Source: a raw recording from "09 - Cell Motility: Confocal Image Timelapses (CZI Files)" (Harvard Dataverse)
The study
Live cells with a constitutive red reporter were imaged hourly in hydrogels (3D culture inferred) to track motility. Conditions are Control, Stiff and CondMed (inferred: untreated, stiffened gel, conditioned medium), each with three gels and three fields per gel, in four sessions. Species, cell type and gel composition are unstated.

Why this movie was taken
It is one routine recording of that collection, not chosen for what it shows: Control, gel 1, field 2, first session. Confocal, 10x/0.30; both panels show the same 639 µm field (598 px, 1.07 µm/pixel). Left, grey: red reporter, maximum projection of 27 planes (nominal step 5.67 µm), so depth is lost. Right: the same signal in red over brightfield (grey, middle plane only), used to track gel drift. 11 frames, 1 h apart, span 10 h, labelled hours 2-12; what hour 0 marks is unknown. Fluorescence is lightly smoothed, gamma 0.65, and the brightest parts saturate. Drift is uncorrected: motion shared by the whole field is gel or stage drift. Cells may brighten or fade by changing depth, and lack of red does not prove lack of reporter. Large round outlines in brightfield are unidentified.

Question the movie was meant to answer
Do cells in an untreated hydrogel move or change shape over these hours, beyond any drift of the gel, and if so how?

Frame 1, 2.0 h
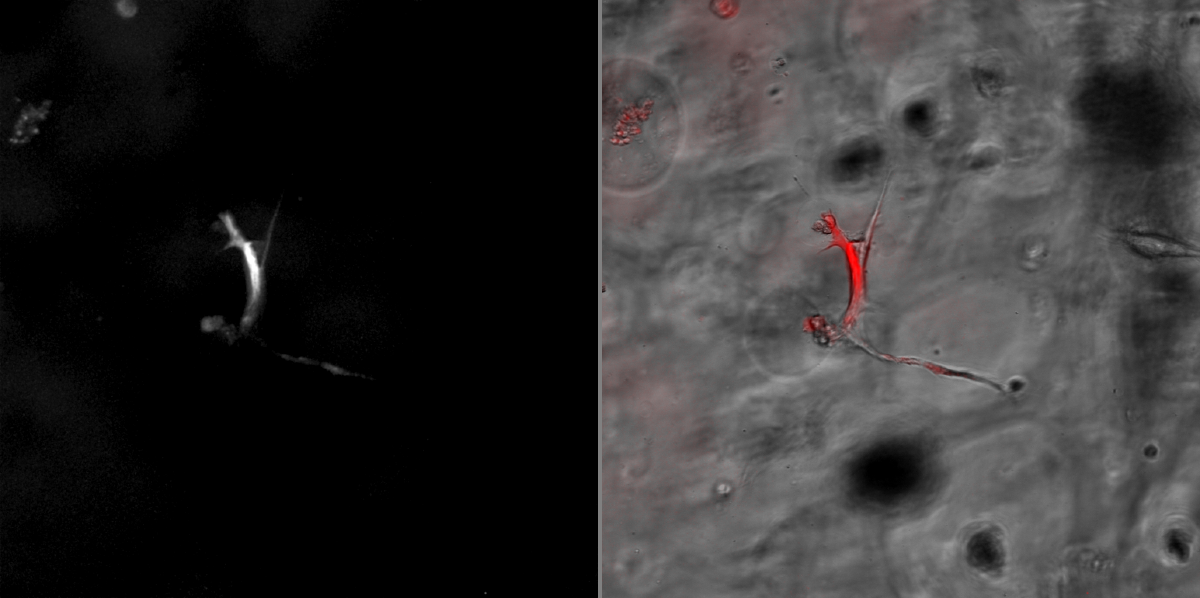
Cells embedded in a hydrogel can move only by negotiating the material around them. In 3D matrices, elongated cells form protrusions, adhere through them and contract to displace the body [PMC6980736], while the mesh yields, is digested or already has gaps. This untreated gel gives the baseline against which stiffening and conditioned medium are compared: do cells reshape or travel on their own?

At 2 h several cells are already spread, so they have found both space and something to hold. The brightest reporter cell is a curved spindle about 130 µm long with short branches at its upper end, a posture that suggests mesenchymal-type protrusion. A fine, straight process runs beside it, from this cell or a close neighbour, and a thin web already spans the gap between the two. Beyond the upper end, brightfield shows a faint thread without detectable reporter that ends in a dark knob some 45 µm away; it could be an old protrusion, a retraction fibre or a strand of gel. A dimmer, slender cell or long extension reaches from near the bright cell's lower end to a small round body, and whether the two are joined is unclear in projection. Near the opposite edge, a spindle-shaped cell shows no detectable reporter, so fluorescence undercounts the spread cells.

Other bodies are round, and one reporter-positive cluster is granular inside a round outline, possibly a fragmenting cell. One frame cannot say which cells are motile; the small isolated round bodies may serve as references for gel drift.

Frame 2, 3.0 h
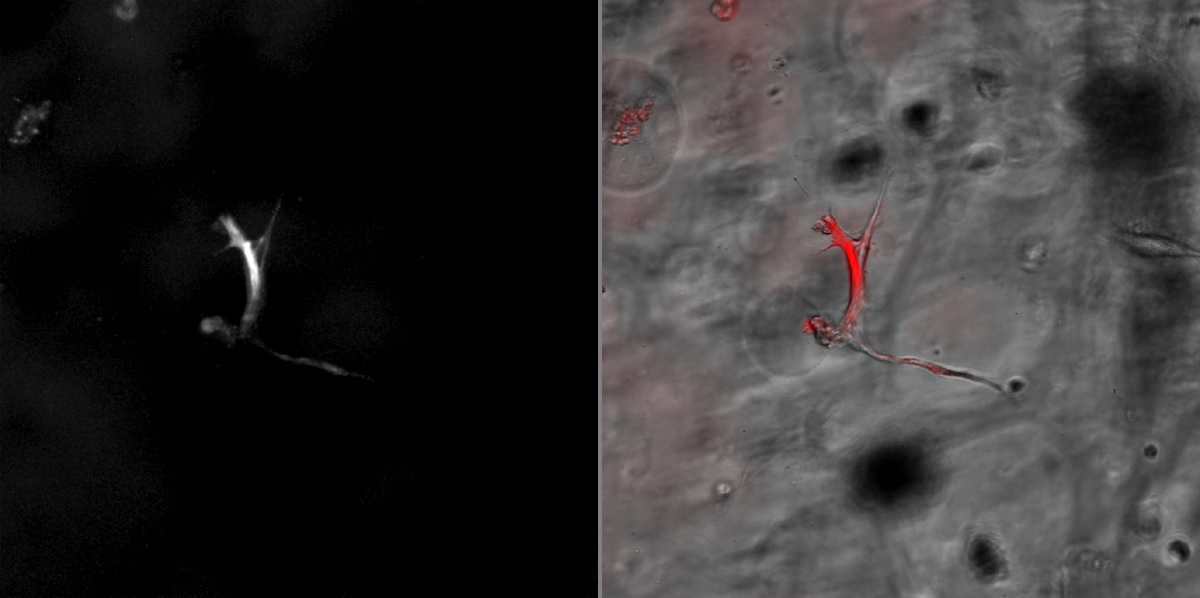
The gel stayed nearly still this hour: the small isolated round bodies and the granular cluster hold their positions to within a micrometre, so drift is negligible. Against that reference the spread cells remodelled without travelling. The brightest cell keeps its curved body and lower end in place, while its upper tip and short side branches shift slightly. The web between it and the fine process has drawn into a distinct strand, so that the two now join in a Y, and reporter roughly doubles at that fork. That probably means cytoplasm entering a branch of this cell, though a neighbour tilting into contact would look similar in projection.

The slender cell's main swelling stays put, but the segment nearest the bright cell, almost empty at 2 h, now carries a faint continuous line of reporter toward that cell's lower end. Cytoplasm is probably moving along a strand already visible in brightfield, although a general rise in background haze makes faint parts easier to see.

Two round bodies near the lower edge also changed, one narrowing and the other now a dark body beside a faint ringed one. Rounded cells may be shifting or changing depth there, so not all round bodies are safe drift references.

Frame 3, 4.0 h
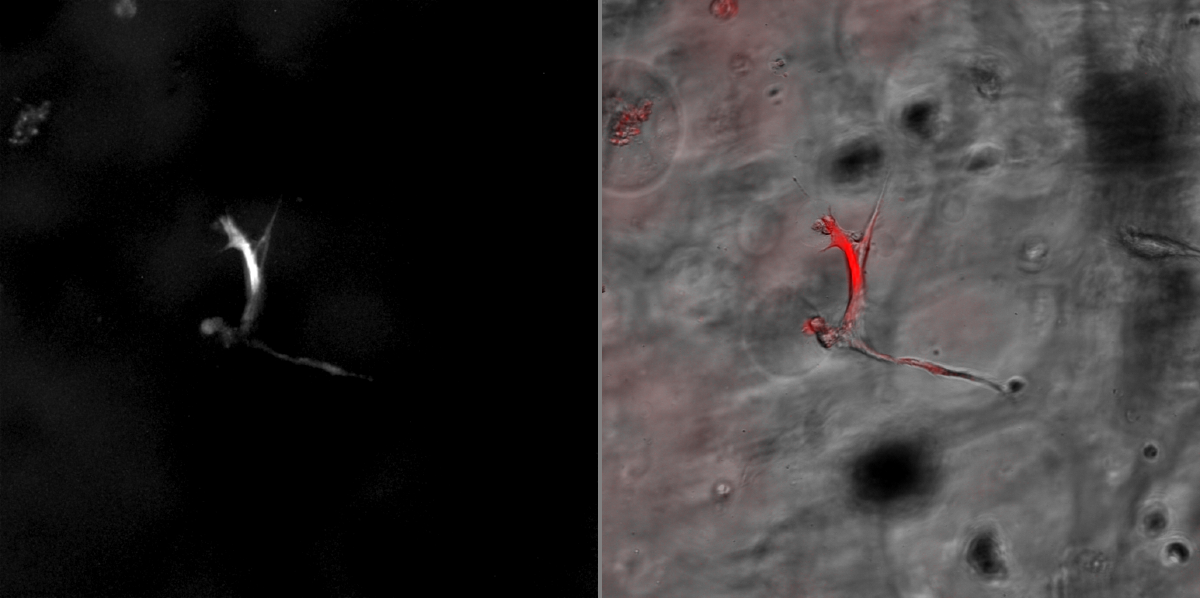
The strand between the bright cell and the slender cell is filling. Reporter in the slender cell's near segment rises again, making a nearly continuous path from its swelling to the bright cell's lower end, while the swelling itself stays in place. Gel drift is well under a micrometre and background haze rose only slightly, so cytoplasm has probably moved into this strand. From which side it came cannot be told, and two overlapping cells would look the same.

The spindle-shaped cell with no detectable reporter, at the field's edge, changes only at its margin. Its inner end, a faint taper at 3 h, looks blunter, with a rough, irregular border, while its body stays within about a micrometre. This may be local ruffling, but a small depth change could mimic it, because brightfield samples one plane; the cell has not advanced.

The bright cell stays anchored, with the same curve and branches, and its uppermost fingers have drawn back by a few micrometres since 2 h. Its fine process keeps the Y-shaped contact but has not filled further, so the inflow I suggested at 3 h gains no support. Near the lower corner, the faint ringed body has become darker and sharper, consistent with rounded cells shifting in depth.

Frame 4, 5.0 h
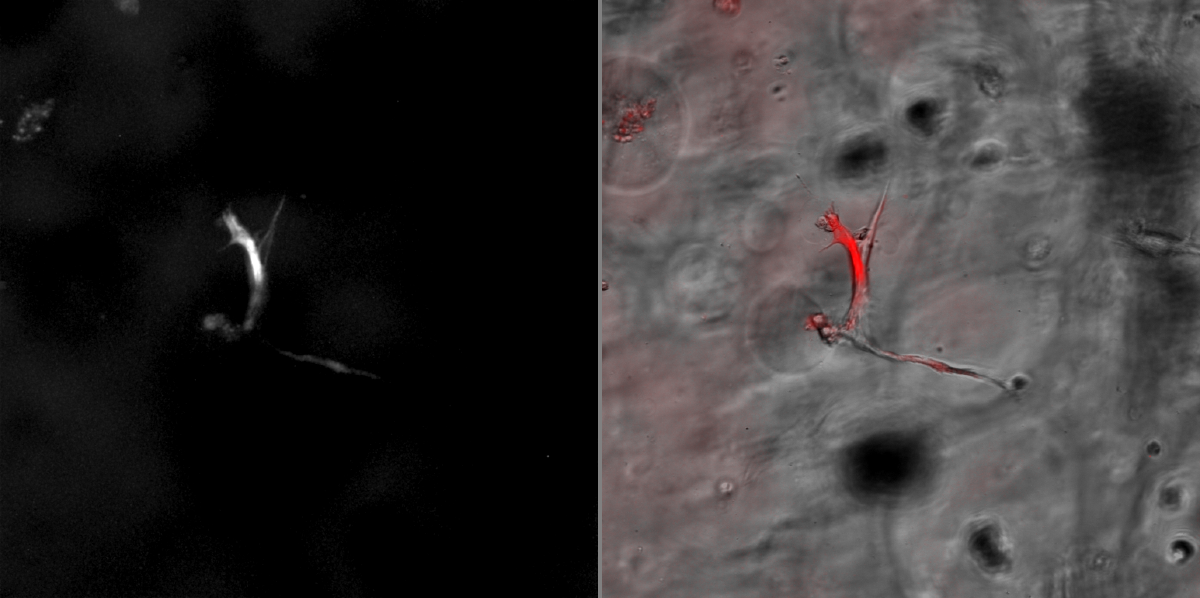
The strand joining the slender cell to the bright cell has emptied again. The segment that filled at 3 and 4 h loses almost all detectable reporter, while its outline persists in brightfield and background haze keeps rising, so weaker detection does not explain it. Cytoplasm has probably drained out of a thin process that stays in place, or the process tilted in depth. The slender cell's swelling only followed the gel, which drifted by 4-5 µm, so the drained contents did not carry the cell outward. The gap favours two separate cells but does not prove it.

The bright cell's lower end stays anchored. Its upper end divides more clearly into short fingers, and reporter begins to weigh slightly toward that end, a hint that cytoplasm is moving forward. The non-reporting edge cell now looks forked at its inner end and shows a short spur near its outer end; its body has not moved, so it is reshaping processes without advancing. Near the lower corner, one rounded body appears about 25 µm away, well beyond the drift, if it is the same body.

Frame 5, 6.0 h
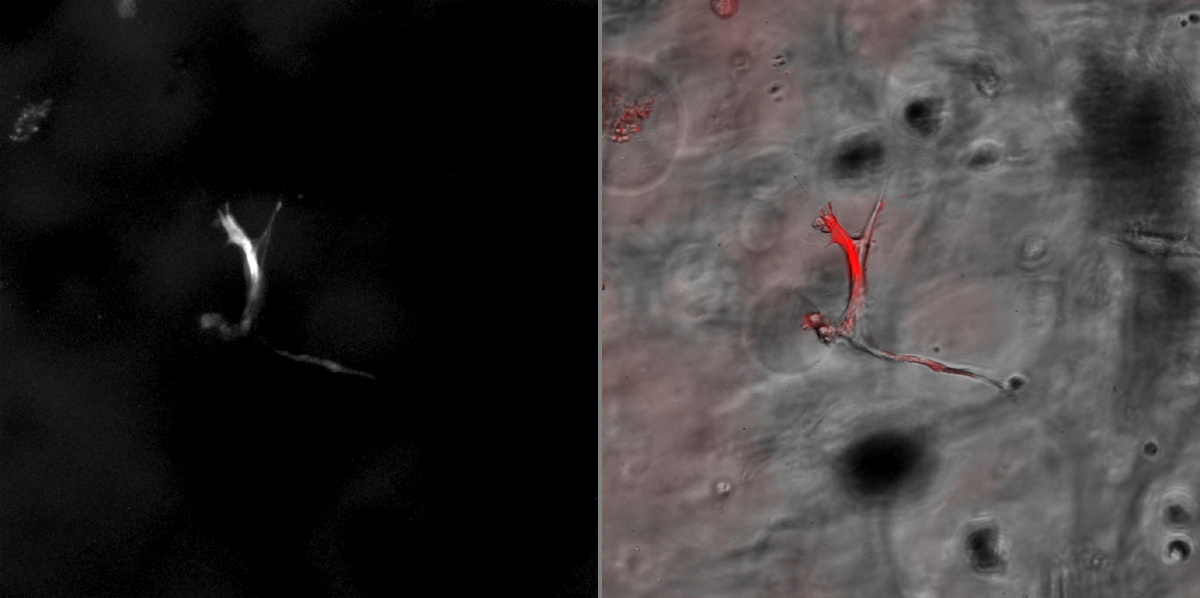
The brightest cell is probing at its upper end while giving up a side branch. The gel drifted sideways by about 3 µm. Beyond that, the tip's fine fingers lengthen, the longest by roughly 4 µm, while the pointed branch on the cell's flank shortens and loses about a third of its reporter. Probably actin is building protrusions at the end while adhesion along the flank weakens. The lower end holds, but reporter continues to shift a couple of micrometres toward the probing end. In the adjoining fine process, reporter now collects in a small bead near its far end, with a thin strand continuing beyond. Its cytoplasm is probably redistributing, though focus could contribute.

The slender cell's swelling only followed the drift, and its near segment stays almost empty, so the filling seen at 3-4 h was brief. The non-reporting edge cell also kept its forked shape.

Near the lower corner, a rounded body lies roughly 20 µm closer to its dark neighbour, again exceeding drift if it is the same body. Rounded migration or passive movement in a loose space could explain this.

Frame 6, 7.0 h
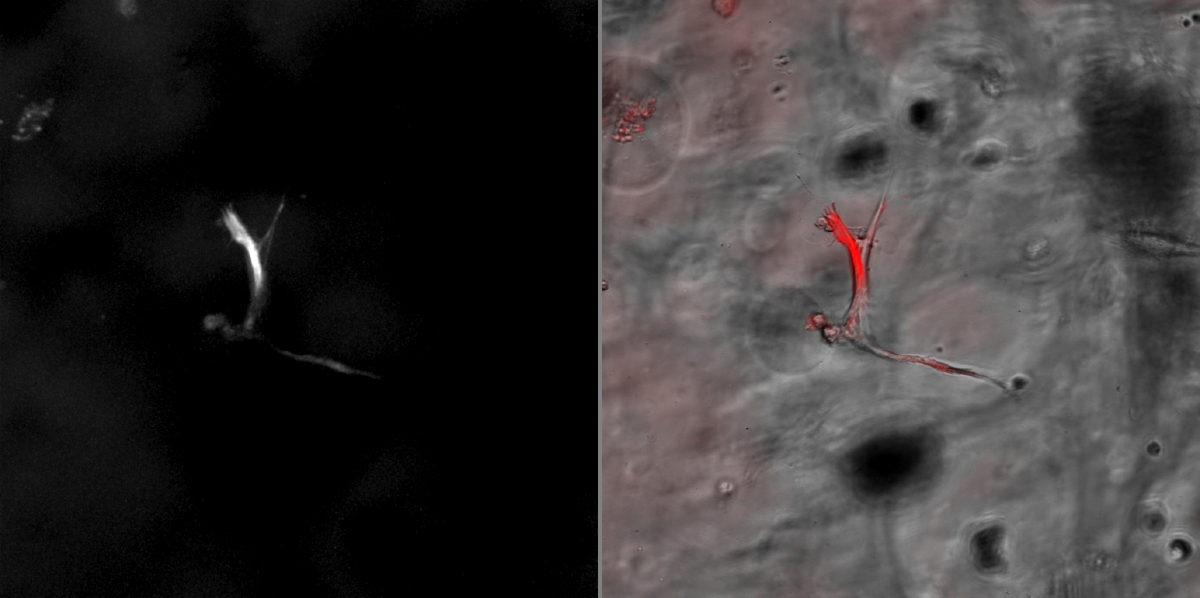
The most mobile candidate is a rounded body near the lower corner, while the spread cells stay anchored. The gel drifted sideways by about 3 µm. Against that, if it is the same body seen at 6 h, this one moved roughly 25 µm the opposite way while its dark neighbour only followed the drift. It also became fainter and more ringed, so it probably changed depth. A body firmly enclosed by mesh should not shift this far, so it probably sits in a loose or fluid-filled space; simple diffusion in water would carry a particle this size some 20 µm in an hour. Amoeboid crawling is possible, but the changes of direction since 5 h and the lack of a visible protrusion fit passive wandering at least as well.

The bright cell keeps its lower end in place and its upper fingers at about the same length, so the 6 h extension has paused. Its flank branch has shrunk to a stub, which probably means the cell is withdrawing side protrusions in favour of its upper end. The bead in the fine process is less distinct. The slender cell's swelling again only followed the drift, which suggests its contents have paused.

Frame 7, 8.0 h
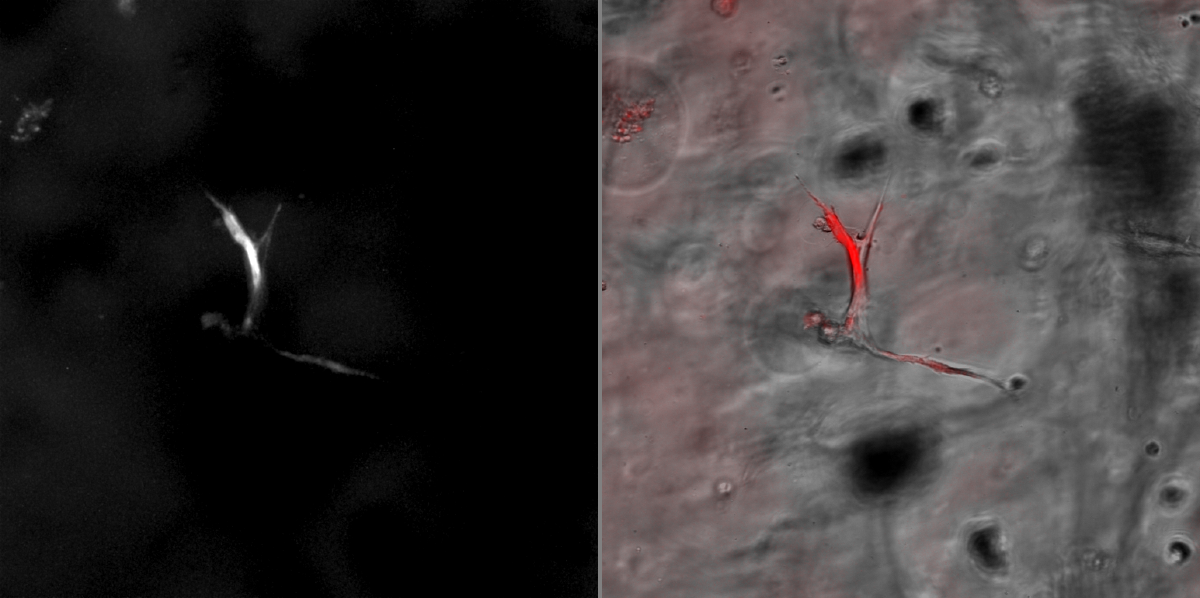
The brightest cell makes its clearest extension so far, sending reporter roughly 20-25 µm beyond the upper end seen at 7 h. Drift was only 1-2 µm, so the gel did not carry it there. The spike follows the faint thread that has been visible in brightfield since 2 h and points straight to the thread's dark knob, which has not moved. The cell is therefore probably refilling an old protrusion or growing along an existing strand that offers space and grip. The short fingers have largely given way to this one spike, and the flank branch is gone, so protrusion has concentrated along one path. The thick upper arm also advances by more than 10 µm, so cytoplasm is following the spike even though the lower end holds.

Reporter near the tip of the adjoining fine process has receded by roughly 9 µm while its strand persists in brightfield; cytoplasm may be draining from it, though depth could contribute. Beside the lower end, a reporter-bearing rounded lobe looks dimmer and less compact, perhaps from reshaping or a depth change.

Near the lower corner, the wandering rounded body appears about 35 µm farther up, away from its nearly fixed dark neighbour, and is darker. This new direction keeps passive wandering and rounded migration both open. The slender cell's contents remain essentially paused.

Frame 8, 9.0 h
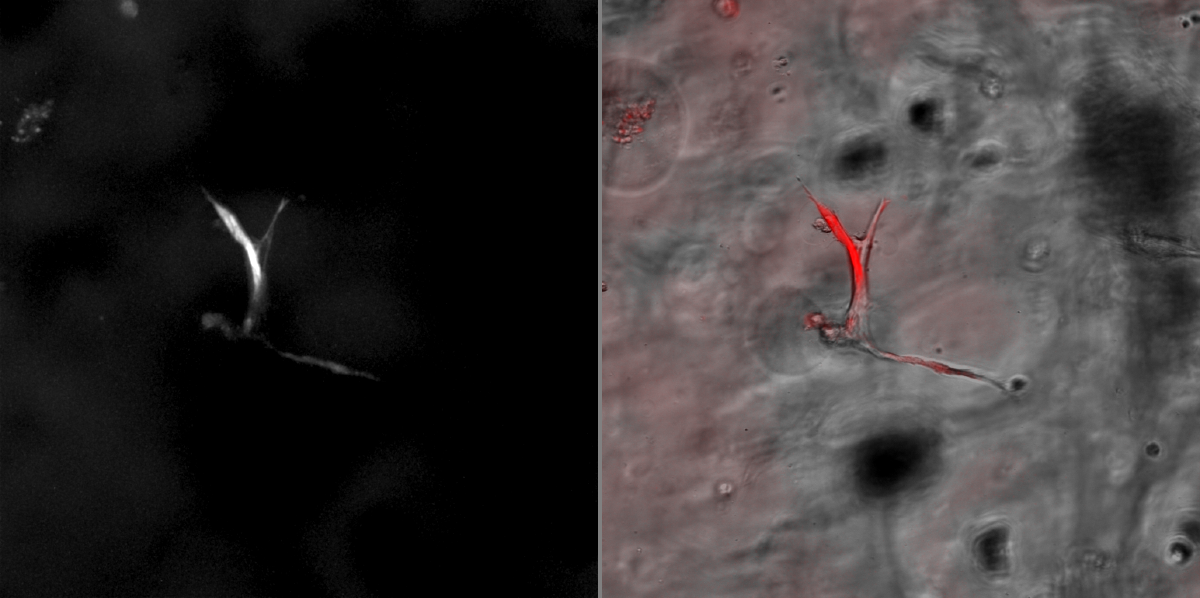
The bright cell sustains its upper protrusion and keeps feeding it. Reporter in the spike reaches roughly 4-8 µm further, against drift of 1-2 µm, and the arm behind it thickens clearly. Its centre of reporter shifts about 3 µm toward that end while the lower end holds, so cytoplasm is moving forward before the rear has let go. The thread's dark knob stays where it was, so this is filling along an existing path more than a tip pushing into new gel. Persistence over two hours suggests actin growth supported by grip.

In the adjoining fine process, reporter again collects near the far end, and the strand beyond it is no longer clear. The draining I proposed at 8 h therefore did not continue; the tip may be gathering cytoplasm, though the strand could have left the imaged plane.

Near the lower corner, the wandering rounded body, if it is the same one, reverses by roughly 40 µm and lies dark and blurred beside its dark neighbour. Repeated reversals without a visible protrusion favour passive wandering in a loose space over directed crawling. The slender cell's swelling only follows the drift.

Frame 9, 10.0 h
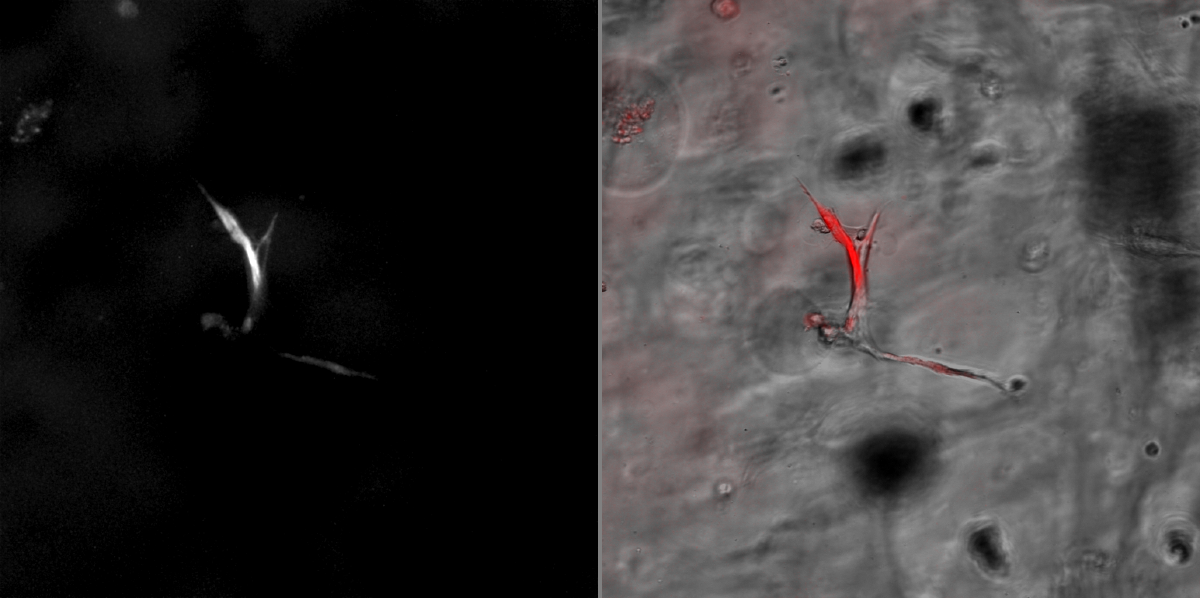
The bright cell is probably reallocating its protrusions, withdrawing one arm while maintaining the other. The fine process shortens by roughly 17-19 µm toward the Y-shaped junction, well beyond the drift of under 1 µm. Because both its reporter and its thick brightfield outline pull back, this is probably real retraction, although tilting in depth could contribute. Adhesion at that tip has probably weakened, letting actomyosin draw it in. The small dark body that has sat in the fork since 2 h now lies under a smooth, concave bridge between the two arms, firmer than the thin line seen there at 7-8 h. Its arc suggests a membrane web or strand under tension.

On the other arm, reporter reaches about 5-8 µm further along the thread, whose dark knob is hard to see at this hour, so cytoplasm is probably filling a thin extension already laid down. The lower end remains anchored.

The slender cell's near segment again loses detectable reporter while its strand persists. Background haze also fell, so outward flow is not established. Near the lower corner, the wandering body is no longer separately visible; its dark neighbour looks larger and uneven, so the two may overlap.

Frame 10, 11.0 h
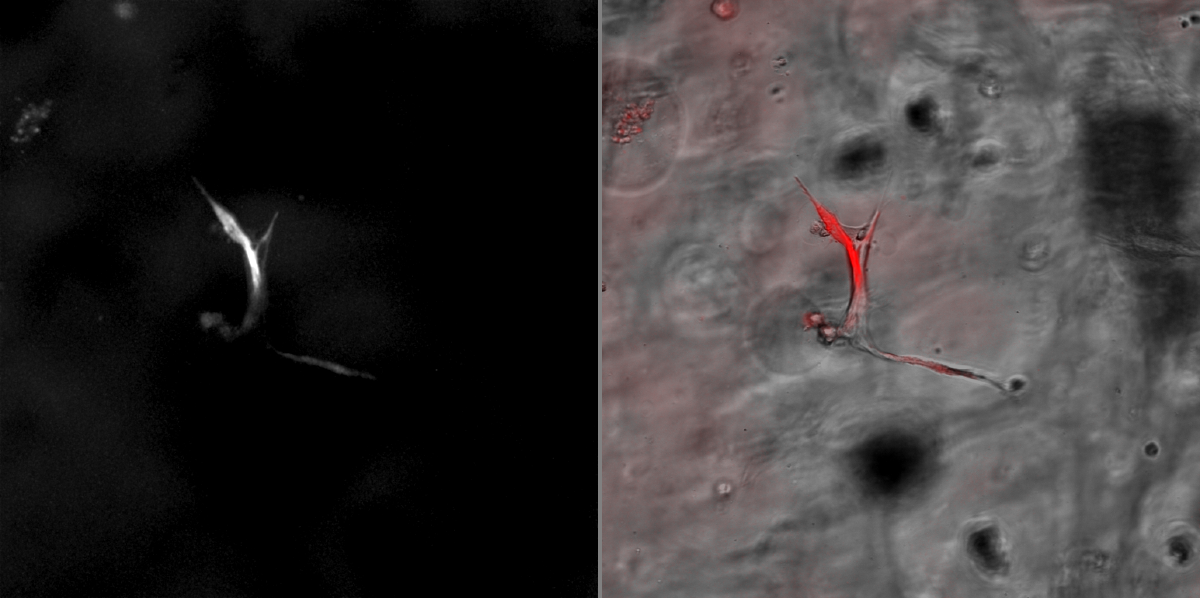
The bright cell has filled its upper spike nearly to the end of the thread while its lower end begins to empty. Faint reporter now reaches up to 9 µm further than at 10 h, though the brighter part of the spike hardly advances and rising haze helps faint signal show. In brightfield the dark knob is clear again within a micrometre or two of where it stood at 2 h, so the spike has occupied an existing path rather than pushing a new tip into the gel. Grip along that path probably sustains it. The fine process holds its length, so its retraction has paused, and the concave bridge still spans the fork.

At the lower end, the compact reporter bead that was bright from 8 to 10 h fades by nearly half although detection improved, so cytoplasm is probably leaving the rear. A smooth, curved band links this end to the neighbouring rounded lobe, much as it did more strongly at 6-7 h. The lobe could be part of this cell, but overlap in depth could look the same.

The slender cell's near segment again shows a little reporter as background haze rises, so the dimming at 10 h probably reflected detection more than outward flow.

